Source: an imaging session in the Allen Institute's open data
# What one direction-selective neuron hears, and what it ignores

A neuron 237 µm below the surface of a mouse's primary visual cortex responded to stripes drifting one way and gave almost nothing when they drifted the other way. Such cells are common. What is unusual here is that 130 of its excitatory input sites were watched together with its cell body, and they told a much less decisive story.

Glutamate arrived for every direction. At the start of the "wrong" direction it arrived in a brief, tall volley, and the cell body barely moved. A dozen inputs followed every grating, much as many thalamic neurons do. Five of these, scattered over different dendrites, were active together even on a blank screen, and four behaved like two axons that each contact the cell twice. On some trials a 6 Hz rhythm swept through most of the inputs.

## The cell and the experiment

A cortical pyramidal neuron collects thousands of excitatory synapses, most from other cortical cells and a minority from the thalamus, which relays the retina. It could become selective for direction in three ways. It could receive more excitation for one direction. It could receive the same amount, but better synchronised. Or inhibition and its spike threshold could discard part of what arrives.

This cell lay at the depth of lower layer 2/3 in an 87-day-old wild-type male, and the experimenter described it as slender-tufted. It carried a green glutamate sensor, iGluSnFR4f, and a red calcium sensor, jRGECO1a. The first reports release onto the dendrites, and the second stands in for firing at the cell body. A SLAP2 two-photon microscope followed the cell body and nearby dendrites in two planes roughly 18 µm apart, giving signals in 5 ms steps. Adjoining spots that appeared to report the same synapse count as one site, which leaves 99 sites in the plane of the cell body and 31 in the second plane.

The head-fixed mouse watched full-field gratings (0.04 cycles per degree, drifting at 2 Hz) for 2 s each, with 1 s pauses. Eight directions and a blank were each shown 50 times, in shuffled blocks, over about 24 minutes. Times run from a light sensor on the screen, so absolute delays may be offset. No running or eye record was available, and brain movement is the only sign of the animal's activity.

Responses are percentage changes in fluorescence. For the cell body they are changes in red relative to green, which cancels brightness changes common to both. "Summed input" means the total glutamate signal at the sampled sites, in which bright sites count for more. It is not the same as synaptic current. All measurements come from this one cell.

## 1. A small bias in the input becomes a sharp preference

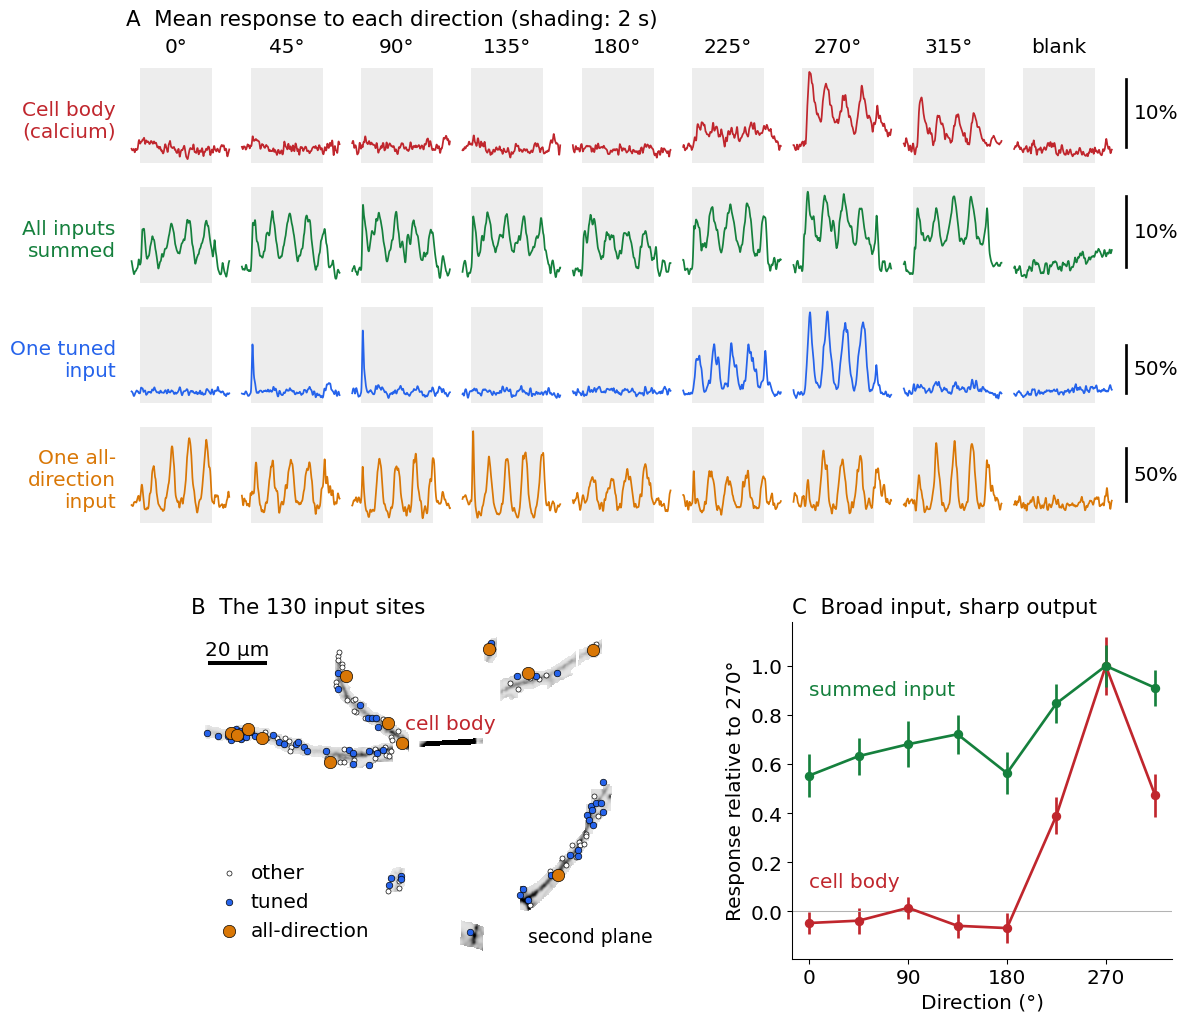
The cell body responded most to the 270° grating, with a mean rise of 5.5%. It gave 2.2% and 2.6% to the two neighbouring directions and between −0.4% and 0.1% to the other five. At 270° its calcium rose once for each passing stripe, as expected of a simple cell (panel A; error bars and bands in all figures are standard errors).

The inputs were far less choosy. Of the 130 sites, 106 followed the 2 Hz passage of the stripes in at least one direction, whereas two appeared to do so during blanks. In 65 the mean response depended on direction more than shuffled trials allow, and every direction was the favourite of at least three. Sites 2–5 µm apart were no more alike in direction tuning than chance predicts.

Their votes nevertheless leaned the cell's way. Forty-one of the 65 preferred one of the cell's three effective directions, against 24 expected from an even spread. Summed input rose by 6.0% at 270°, by 4.1% in the opposite direction and by at least 3.3% for every grating. The preferred direction thus brought about 1.5 times the glutamate of its opposite (95% interval 1.1–2.1). On a scale where 0 means equal responses to all directions and 1 means a response to only one, the input scored 0.10 and the output 0.85.

The bias survived on trials with little brain movement, and with all sites weighted equally. It was uneven, however: the ratio was 1.8 in the plane of the cell body and 1.1 in the second plane. Much of it was also shared across sites and could include glutamate from neighbouring synapses. Without the shared part, 31 sites rather than 41 favoured the cell's directions, no longer clearly above chance.

A threshold could do the sharpening. Directions that deliver up to about 70% of the best input produce no sustained output, and the few that deliver more break through. Inhibition could contribute, and the calcium sensor's own nonlinearity probably exaggerates the effect.

Synchrony may help on some dendrites. In layer 4, thalamic inputs are known to add in step for the preferred direction and out of step for its opposite (Lien and Scanziani, 2018). Over all sites, the summed 2 Hz swing did not single out the preferred direction: it was 2.8% at 270°, 2.4% at 90° and 3.2% at the ineffective 45°. But the two planes disagreed. In the plane of the cell body the swing was 4.1% at 270° against 2.5% at 90°, mainly because the inputs were better in step, and the three effective directions gave the three largest swings. The second plane did the reverse (1.6% against 2.7%). Both differences were reliable across trials, but too few sites were sampled to say which is typical of the cell.

## 2. The cell barely answers a volley from the wrong direction

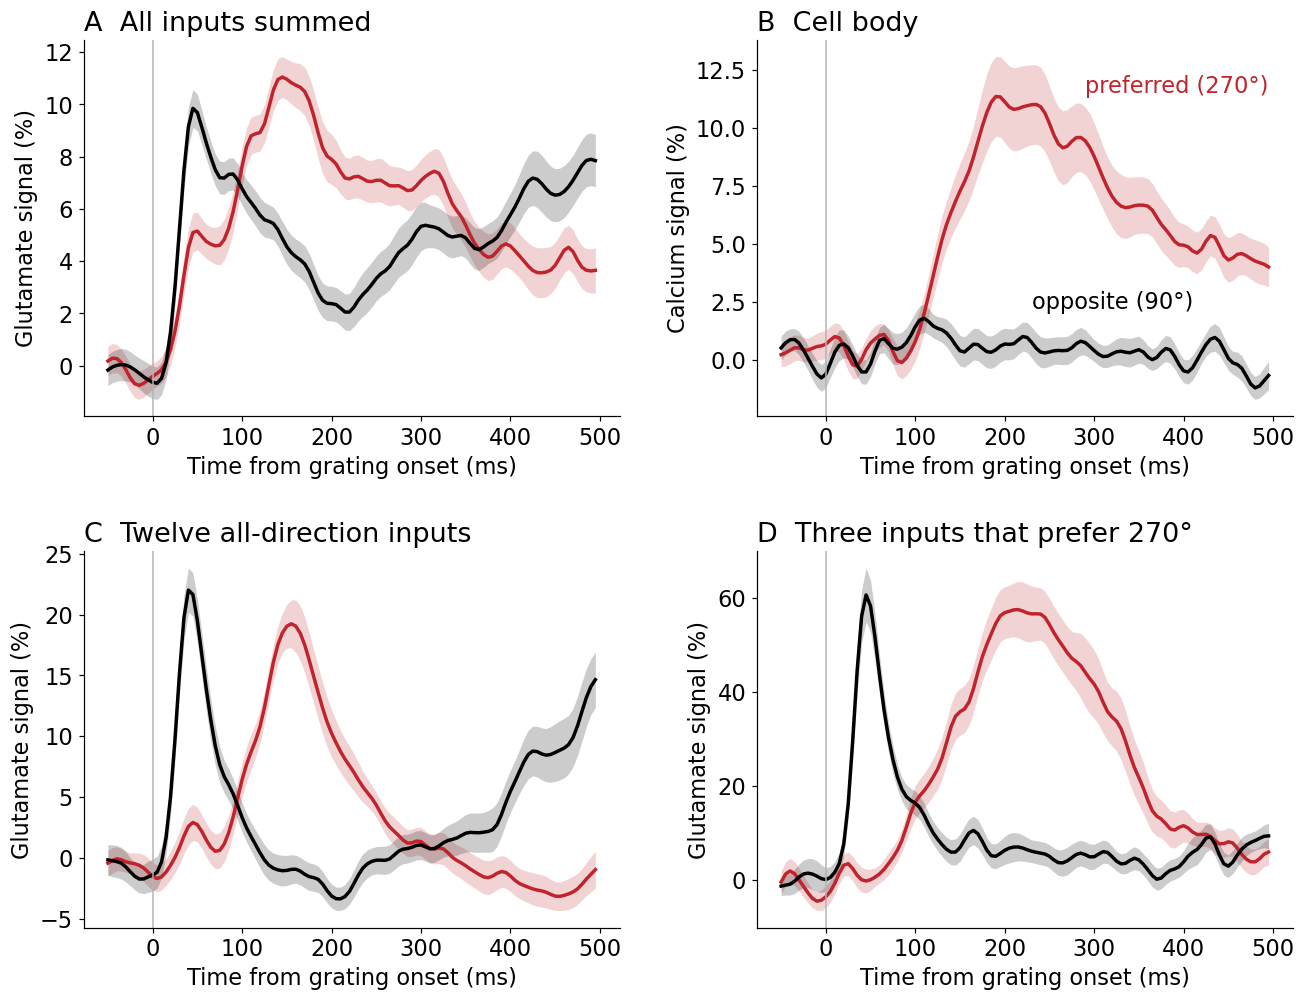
For the first tenth of a second, summed input favoured the wrong direction. Between 30 and 80 ms after onset, the 90° grating delivered twice as much glutamate as the preferred one (8.3% against 4.3%). This volley peaked at about 10% near 50 ms. The preferred grating built more slowly, to 11% at 145 ms.

The two similar peaks had very different results. In the 200 ms after the early one, the cell body rose by 0.8 ± 0.5%. In the 200 ms after the later one it rose by 9.3 ± 1.5%.

Four-fifths of the early excess came from the twelve bright sites that followed every grating (panel C). Between 30 and 80 ms they gave 16% to 90° and 2% to 270°, while the remaining sites together gave 6% and 5%. With all sites weighted equally, the early advantage of 90° disappeared, and its peak reached only about 70% of the preferred one.

A few selective inputs joined the volley. Three strong, sharply selective sites preferring 270° gave a brief onset response of 37–59% to the opposite direction, and 8% or less to their own in the same window (panel D). They then fell almost silent for the rest of the opposite grating. Strongly selective inputs as a group showed no significant early reversal.

A grating that has just appeared has hardly moved. The first response therefore probably reports where light and dark stripes landed, and that 90° won may simply reflect its starting position. Why did the cell body barely answer? The volley was shorter, about 120 ms at half height against 265 ms, so the cell may need excitation that lasts. An abrupt onset may also recruit fast inhibition. Or the brightest sites may deliver less current than their glutamate suggests, leaving the volley below threshold. Neither inhibition nor voltage was measured, so all three remain guesses.

## 3. Twelve inputs report a place in the visual field

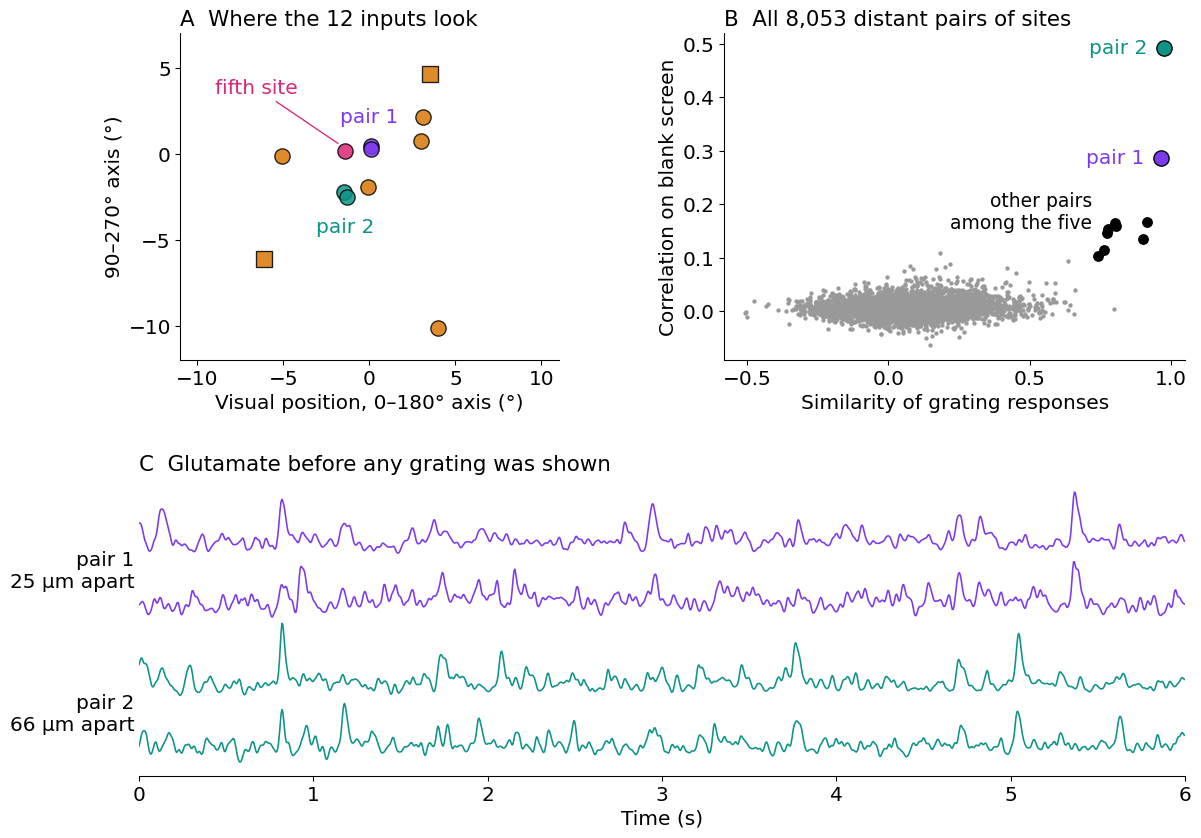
Twelve sites, 9% of the sample, followed the stripes in all eight directions. Typically their weakest direction still gave about half the swing of their best. They lie at one end of a range of tuning widths, and seven of them had enough bias to count among the 65 tuned sites. Together they supplied 29% of the mean evoked glutamate and about half of all the 2 Hz modulation. The way they were singled out favours large, bright sites, and with all sites weighted equally those shares were 13% and about a quarter.

Their timing had a simple explanation. An input that watches one small patch of the screen should peak whenever a stripe crosses that patch, whatever the direction. Given seven directions, this rule predicted each site's peak time in the eighth with a median error of 16 ms in a 500 ms cycle. With directions shuffled, the error was 125 ms.

Repeating stripes reveal only the relative positions of these patches. They lay close together, ten of the twelve within 6° of the group's centre (panel A). Ten sites peaked in the same part of the stripe cycle. The other two, drawn as squares, peaked roughly half a cycle away, as inputs preferring the opposite contrast would.

These inputs were also early. Their first response reached half height at a median of 29 ms, against 52 ms for other sites with a measurable onset. Against sites with equally clear signals the gap shrank to 10 ms, and a few tuned sites were just as fast.

Early, weakly tuned, stripe-following responses are what many thalamic relay cells would supply, and location-sensitive thalamic axons branch extensively at this depth (Zhuang and colleagues, 2021). This cell therefore probably receives direct thalamic input, although no axon was traced. The same study found direction-selective thalamic axons branching even more densely here, so the tuned inputs need not all be cortical.

The twelve sites even seem to register where the mouse was looking. Their timing wandered by about 50 ms from trial to trial. When they ran early for one direction, they ran late for its opposite in the same block (correlations of −0.38 to −0.75 on the four axes). A general change in response speed would move both the same way. Shifts of gaze of 2–3° would produce the opposite movements seen.

## 4. Five distant synapses fluctuate together

Most inputs fluctuated almost independently from moment to moment. In the pauses between gratings, the median correlation among 8,053 pairs of sites at least 5 µm apart was 0.01, and 99% of pairs fell below 0.05.

Five of the all-direction sites broke this pattern. The ten pairings among them took ten of the top eleven places (panel B above). Two pairs stood out further. One, on separate branches 25 µm apart, had a correlation of 0.29. The other, 66 µm apart, reached 0.49. Within each pair the average responses to gratings were almost identical (correlations of 0.96 and 0.98), and the inferred patches of visual space agreed to within 0.4°. The remaining pairings, including those with a fifth site in the second plane, had correlations of 0.10–0.17.

The gratings did not create this coupling. It persisted in the long stretches before the first grating and after the last, at 0.29 and 0.37 for the two pairs (panel C). Glutamate spillover cannot span such distances. Movement and scanning artefacts are unlikely too: other sites on the same scan lines were typically uncorrelated, and two other strong all-direction sites did not join in.

The simplest explanation is that each pair is one axon making two synapses on different dendrites. Release at a synapse is probabilistic, so even twin synapses would agree only part of the time. The weaker links could arise if these axons share a retinal driver, since all five look at points within about 3° of each other. Tightly synchronised but separate neurons would look much the same. In either case, five of the most strongly modulated synapses in the sample carry largely one message and deliver it to several branches at once.

## 5. A 6 Hz rhythm sometimes takes over the inputs

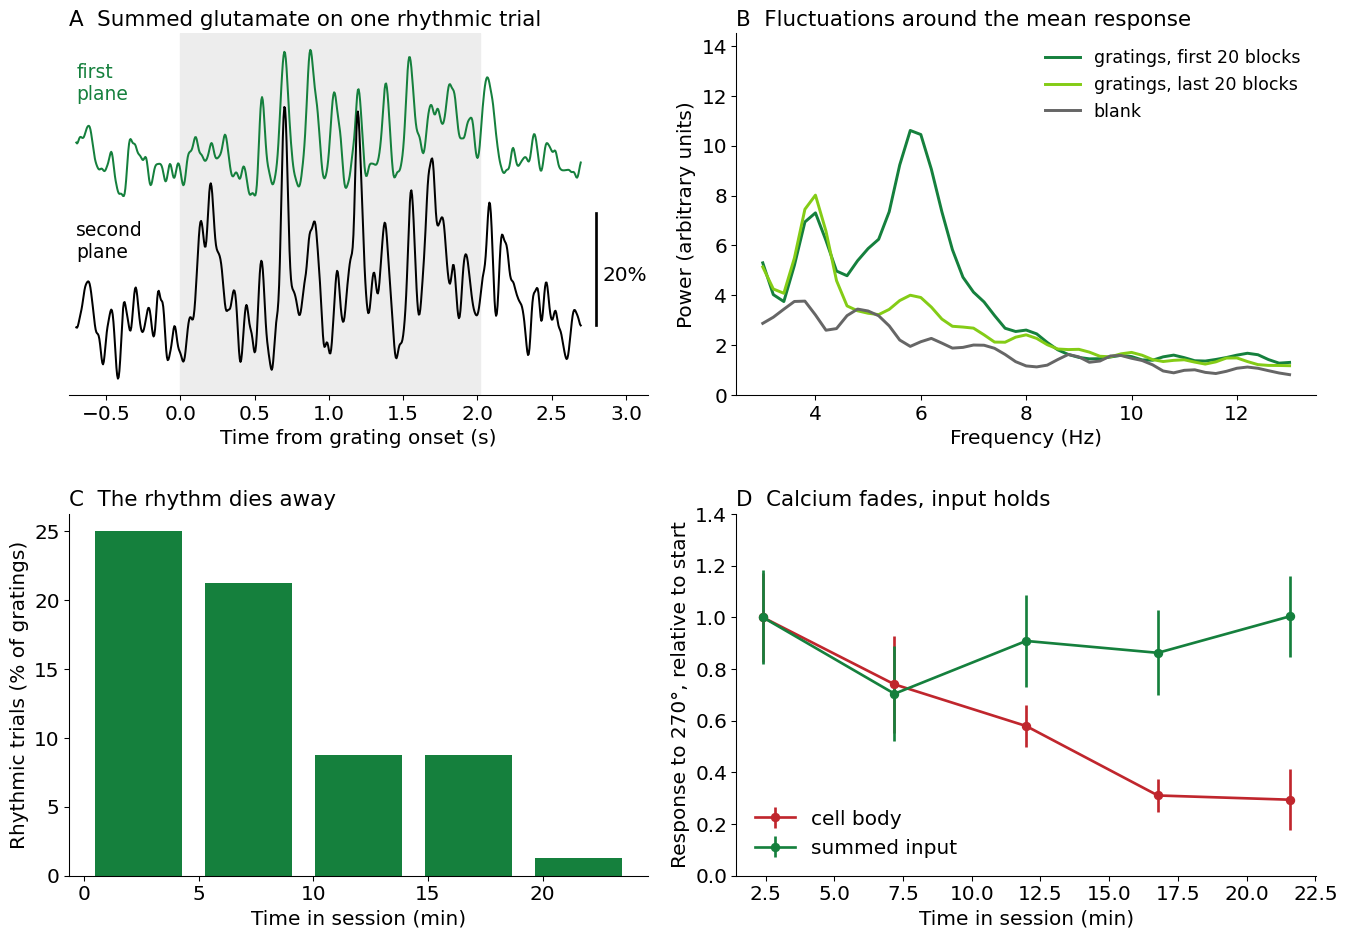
On 52 of the 400 grating trials, the summed input broke into an oscillation, with more than three times the usual power near 6 Hz (panel A shows one of the strongest). None of the 50 blanks did so. The rhythm typically ran at 5.9 Hz, grew over the first second and ended with the grating.

It was widespread. About four-fifths of the sites took part, and the two planes oscillated together (coherence 0.82, where 1 is perfect). The all-direction inputs ran about 10 ms ahead of the other sites. The rhythm was scarcely related to sideways oscillations of the image, and it occurred mainly when the brain was still: on 2 of the 100 trials with most movement, against 50 of the other 300.

Six hertz is three times the stripe rate, so the stimulus may help to pace it. It was not a fixed harmonic, however. Its frequency mostly ranged from 5.2 to 6.6 Hz, and its phase varied between trials. Direction seemed to matter, with 15 episodes at 225° and few at 0° or 180°.

During the rhythm the inputs followed the stripes about a quarter less strongly. Whether the output suffered is unresolved. The cell body's response halved when measured as red relative to green, but was unchanged in red alone.

The rhythm then died away, from 20 of the first 80 gratings to 1 of the last 80. The same decline held among still trials, and the 2 Hz signal did not fade with it, so neither growing restlessness nor a failing sensor explains it well.

Related 3–5 Hz oscillations reduce visual responsiveness in awake mice (Einstein and colleagues, 2017) and have been tied to the loop between thalamus and cortex (Nestvogel and McCormick, 2022). The early timing of the thalamus-like inputs fits such an origin. Oscillations of 4–8 Hz are also reported to grow as a stimulus becomes familiar over days (Kissinger and colleagues, 2018). Over minutes, this one did the reverse. Habituation or a slow change in arousal could be responsible.

## 6. The inputs barely adapt, while the calcium response fades

Over a 2 s grating, the tuned inputs held steady. At their preferred directions they averaged a 15% response in both the first stripe cycle and the fourth. Of the 58 tuned sites outside the all-direction group, four declined and five grew. Summed input fell by 15% of its initial size, some of which may be slow dimming of the tissue by blood flow.

When a grating ended, 13 sites gave an extra burst within about 100 ms for at least one direction. This is expected if the disappearing stripes leave their patch suddenly brighter or darker. Summed input was back at baseline within 200 ms.

The inputs were also steady across the session. Their summed response to 270° was 6.8% in both the first and the last ten blocks. Tuned sites' direction curves agreed between the two halves of the session (median correlation 0.77) almost as well as between alternate trials (0.80).

The cell body's response, meanwhile, fell from 9.5% to 2.8% (panel D above). It is tempting to read this as a neuron habituating downstream of unchanged excitation. But its resting red fluorescence fell by 29%, and the experimenter noted late bleaching of the cell body. Roughly three-quarters of that red light appears to be leakage from the green sensor, so the calcium sensor itself probably lost about half its brightness. Sensor loss and reduced firing cannot be separated. The sampled synapses showed no matching decline, although a drop of a fifth could have gone unseen and would matter near a threshold.

## What the cell appears to do

This neuron receives a broad, steady supply of excitation. Some of it comes from a few early, partly redundant inputs that report stripes crossing one small region of space. Much of the rest comes from tuned inputs that disagree with one another but together lean toward one direction. The cell turns that modest lean into a nearly exclusive response, and it passes over a brief volley at the start of the opposite direction. A threshold could account for much of this, perhaps helped by inputs arriving in step on some dendrites. Inhibition and the thousands of synapses outside this sample may matter as much.

